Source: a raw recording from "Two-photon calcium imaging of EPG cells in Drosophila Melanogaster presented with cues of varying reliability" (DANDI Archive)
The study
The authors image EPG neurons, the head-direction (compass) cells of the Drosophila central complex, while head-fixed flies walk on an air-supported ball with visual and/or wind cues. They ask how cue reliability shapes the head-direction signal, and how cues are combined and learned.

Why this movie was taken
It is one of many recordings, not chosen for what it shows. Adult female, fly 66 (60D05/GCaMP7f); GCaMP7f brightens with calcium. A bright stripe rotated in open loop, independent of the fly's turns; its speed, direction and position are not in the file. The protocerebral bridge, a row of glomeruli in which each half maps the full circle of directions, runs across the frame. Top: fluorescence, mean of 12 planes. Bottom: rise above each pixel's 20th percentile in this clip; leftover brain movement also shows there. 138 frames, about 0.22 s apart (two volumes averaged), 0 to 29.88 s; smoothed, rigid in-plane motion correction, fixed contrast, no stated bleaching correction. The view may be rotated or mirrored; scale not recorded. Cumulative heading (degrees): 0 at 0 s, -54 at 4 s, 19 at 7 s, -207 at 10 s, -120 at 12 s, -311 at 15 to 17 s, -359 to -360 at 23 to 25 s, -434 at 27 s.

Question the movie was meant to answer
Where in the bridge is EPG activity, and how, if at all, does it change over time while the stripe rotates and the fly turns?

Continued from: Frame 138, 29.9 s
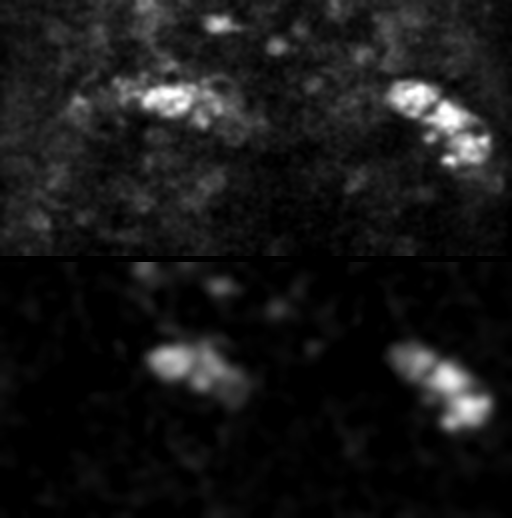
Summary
EPG compass neurons probably keep one direction-coding bump through local excitation and broad inhibition, and it appears once in each bridge half. At 0 s, calcium is high beside the midline in one half (the first) and laterally in the other. The bump probably went about once around the ring by 4.4 s. It reached mid-half at 5.0 s, reversed to the seam by 5.9 s, and moved on again to the first half's lateral side, where it strengthened by 9.6 s.

From 10.0 to 12.6 s it swung between the seam side and mid-half through broad, weak activity, so its route and lap count there are uncertain. It held from 13.5 to 15.3 s, advanced (medially in the first half, laterally in the second) by 16.1 s, partly returned by 19.0 s, advanced again from 20.5 to 22.0 s, retreated by 24.6 s, advanced by 26.8 s and began slipping back by 29.4 s.

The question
The movie answers where activity is clearly, and what moves it only partly. EPG activity usually forms a band of a few glomeruli in each half, both bands shifting in the same direction along the bridge. The frames at 0, 13.5, 20.9 and 29.9 s show this: the lateral and medial groups of 13.5 s give way to mid-half activity at 20.9 s, and the final position lies about one glomerulus from that at 0 s.

Turning probably contributes. From 3 to 7 s the bump reverses whenever heading does, moving opposite to it along the bridge, the sense also seen in another fly in closed loop. It is not enough: the bump moves at 15.7 s, 20.5 to 20.9 s and 23.1 to 24.6 s while listed heading is flat or nearly so, and it holds while heading falls 126° from 13 to 15 s. Stripe input or internal drift could explain the rest.

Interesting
1. After 15.7 s the EPG bump shuttles over roughly three glomeruli, sometimes moving two within half a second. In another fly's open-loop recording, with heading flat, the bump instead circled steadily one way at about 90° per second. Here two inputs may compete, or the stripe may reverse. The shuttling is fairly certain, its cause is not. Aligning the bump with stripe position and full heading, then repeating in darkness, would test this.

2. The bump often weakens and broadens in transit and strengthens while holding (1.7, 7.2, 13.5 and 20.1 s). Recurrent excitation may rebuild it, or GCaMP7f lag may blur movement. Near 10.0 s the peaks fall but total calcium barely drops, which suggests redistribution. Confidence is moderate, because the bump also weakened while holding at 27.3 to 28.8 s. Modelling the sensor's kinetics, or EPG voltage imaging, could separate these.

3. Spots off the bridge brighten at particular bump positions: those near the midline at 0 and 6.5 s, another at 13.5 and 20.9 s, sometimes with a lag. They are probably EPG cell bodies or neurites with slower calcium. Tuning is likely, identity less so. Single-cell labelling with simultaneous soma and glomerulus imaging would test it.

